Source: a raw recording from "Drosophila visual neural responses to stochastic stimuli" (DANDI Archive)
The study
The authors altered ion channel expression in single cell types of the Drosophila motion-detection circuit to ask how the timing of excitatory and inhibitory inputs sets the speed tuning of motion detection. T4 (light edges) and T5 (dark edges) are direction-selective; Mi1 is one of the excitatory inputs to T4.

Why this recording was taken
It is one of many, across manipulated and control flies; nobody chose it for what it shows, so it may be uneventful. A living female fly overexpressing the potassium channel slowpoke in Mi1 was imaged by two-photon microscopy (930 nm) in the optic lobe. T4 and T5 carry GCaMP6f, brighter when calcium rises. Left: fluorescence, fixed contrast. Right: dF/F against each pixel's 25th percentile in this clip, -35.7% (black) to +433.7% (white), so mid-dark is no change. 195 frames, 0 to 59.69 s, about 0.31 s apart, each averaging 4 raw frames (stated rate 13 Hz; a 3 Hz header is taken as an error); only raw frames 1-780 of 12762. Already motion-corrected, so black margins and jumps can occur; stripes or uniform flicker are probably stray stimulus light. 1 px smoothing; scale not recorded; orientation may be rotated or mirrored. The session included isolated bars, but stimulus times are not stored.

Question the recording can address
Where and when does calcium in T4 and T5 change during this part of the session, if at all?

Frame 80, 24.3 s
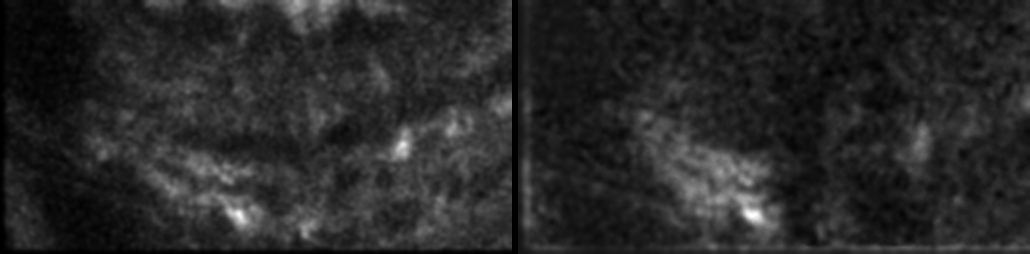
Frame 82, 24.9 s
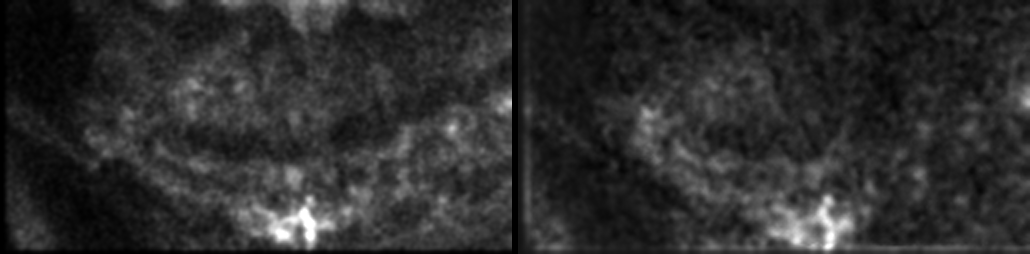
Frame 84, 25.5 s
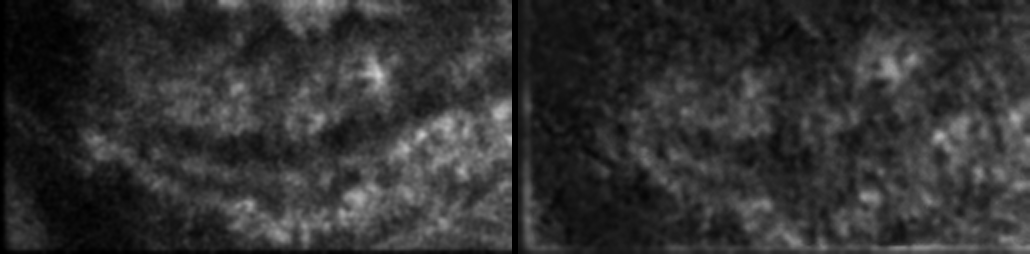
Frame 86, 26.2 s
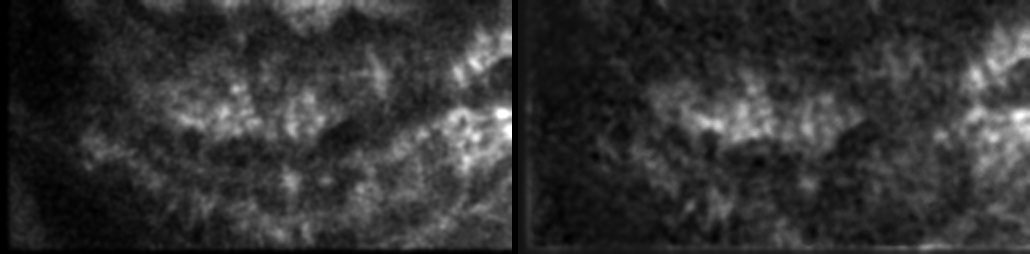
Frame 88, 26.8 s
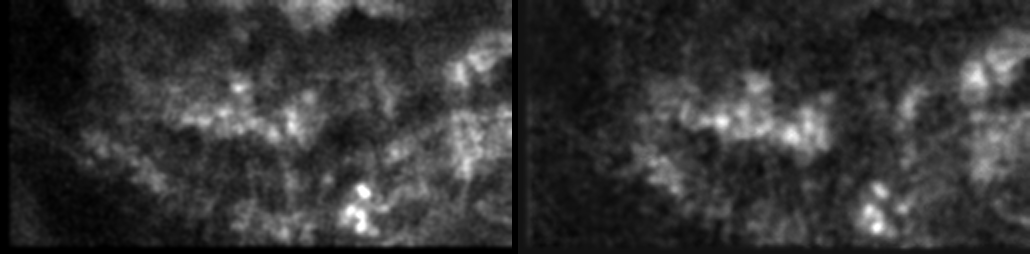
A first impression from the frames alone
A second response runs ahead of the main front in one forward sweep but with or behind it in the other. Frames: in the first forward sweep the compact seam-side spot and the star-shaped upper-band patch peak near 13.5 s, about 1.2 s after the main lower-band front is strongest at mid-band (12.3 s). In the second forward sweep almost the same two places lead. The upper patch is active at 22.2-23.7 s and the spot is strong at 23.7 s, while the front is still at the starting end; both fade before the front passes (about 24.6-25.2 s). The main front behaves alike in both sweeps, so the timing between the two sets of processes changes by roughly 2 s or more. Knowledge: T4 and T5 signal opposite contrast edges, and lobula plate layers should map the same visual space. Inference: the leading response could follow another edge of the stimulus (front versus rear of a bar), or belong to cells with a different polarity or direction preference. One moving edge read through one shared map does not explain it.

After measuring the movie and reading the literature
Small brain patches fire early to one edge
In one fly's motion-detecting brain area, two similar waves of activity, probably driven by a bright edge and then a dark edge, were accompanied by three small spots that fired about one to two seconds ahead of the second wave but about a second behind the first, seen once for each wave.

T4 and T5 neurons report moving light and dark edges, through direction-specific layers that map visual space (established; passages). The first reader saw two waves along the lower band and noticed that a spot and an upper patch trailed the first wave but led the second.

What could not be tested comes first: stimulus times, receptive fields and repeats of a sweep are missing. The available stability test went against a fixed property. Of the 15 early blocks, 6 also respond in the opposite-direction pair, and 5 keep the common delay.

The timing itself is real, once. The mid-band front peaks at 12.3 and 24.6 s, the spot at 13.5 and 23.7 s, and the top of the patch at 13.5 and 22.5 s, so lags go from +1.2 s to -0.9 and -2.2 s. Positions agree within a few pixels, and equal frame shifts elsewhere show no response, though a pure depth shift cannot be excluded. Three corrections: the spot fires again with the front at 25.5-26.5 s; the patch is at least two sites whose order reverses; and the upper site fires weakly as the first stimulus begins.

The sweeps are probably a light edge then a dark edge. Stray light in an empty corner rises, holds and falls accordingly, as in two of five other flies. The front runs the same way in both sweeps and reverses in the next pair. Another laboratory opens T4/T5 sessions with such edges; the source paper was unavailable.

Of 121 paired blocks, 15 in four clusters lead the shared 12.3 s delay, but 26 lag. Early activity above 1.0 is more than background: 17 of 259 blocks at 22.1-24.0 s, none in five steady-light windows. It is not peculiar to the dark edge, however, since 15 of 259 exceed 1.0 around the light-edge onset, mostly elsewhere. One control fly shows early blocks, 26 of 128, but half have late first-sweep peaks and many fire in steady light, so it is only suggestive; three flies show at most one, with little power.

The simplest reading, about even odds, is that other T4/T5 processes with their own place and preference respond near edge onset. The close rival is sporadic or generic onset activity. Averaging four raw frames cannot create leads this long, but a one-minute excerpt can make a single event look systematic. An offset between ON and OFF maps has little support. Repeats in the full recording, aligned to stimulus times, would decide.

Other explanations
1. Sporadic local activity, or a generic off-front burst around any edge onset, not tied to polarity (about 40%). For: patch and spot fire at 16.3-20.3 s in steady light; 4 of 15 early blocks exceed 0.6 at 18.9-20.8 s; 15 of 259 blocks exceed 1.0 around the light-edge onset; 5 of 6 testable early blocks keep the common delay in the opposite pair. Against: 0 of 259 blocks exceed 1.0 in the five steady-light windows.
2. Displacement or focus change (about 5%). For: frames 44-45, 73, 75 share 1.7-2.3 px shifts; star versus x-shift r=0.45, spot 0.35. Against: frames 110-111 shift equally with star at 0.0; spot (frame 78) and lower site (frame 76) fire at shifts under 1 px. A pure z-shift cannot be excluded.
3. Slowpoke in Mi1 (under 5%). The main delay equals the controls'; the control cluster is only suggestive, so this is weakly tested.
4. Front and rear of one bar (under 5%). Against: 12.3 s separation with about 6 s of steady light.
5. Stray light (under 2%). Against: about 3 grey levels and smooth, while responses are compact.

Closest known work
Nearest: PMC13211874 (opened). T4/T5 recordings 'always started by showing ON and OFF edges moving into four directions', and terminals were clustered by position and timing of their preferred-direction response. Same: edges at the start; terminals differ in contrast preference and timing. Differs: another laboratory; no site that leads in one polarity and follows in the other in the passages read. Left as new: only this single-trial early firing at about 4 sites, not a mechanism.
PMC8769539 (passages opened): terminals in one fly differ in tuning and receptive-field place. Differs: maps, not a latency flip.
PMC5582866 (passages opened): T4 ON, T5 OFF, four layers. Differs: no wave-versus-patch timing.
PMC8371135 (passages opened): T5 receptive fields have ON and OFF subunits. Differs: no early local response.
PMC5047565 (passages opened): direction-specific lobula plate regions. Differs: gratings, no polarity timing.

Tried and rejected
Focus or shift as main cause: unlikely, equal shifts at frames 110-111 show no star. One site split by misregistration: rejected for spot and star; the 'patch' is two sites. Front/rear of one bar: unlikely. Stable polarity-dependent lead: not supported, 5 of 6 testable blocks on time in the opposite pair. My first reading of rec_15982924 as a clear repeat: withdrawn, because 14 of 26 sweep-1 peaks lie late in the window and the same blocks fire in steady light. Data processing: averaging 4 raw frames limits timing to 0.31 s, too coarse for fine lags but it cannot make 0.6-2.2 s leads; dF/F baseline and display were bypassed by using the registered left panel, though that panel is clipped and 8-bit. The 60 s excerpt allows only one sweep per polarity and direction and could make chance events look systematic. Search windows affect block counts (15 of 121 versus 12 of 101).

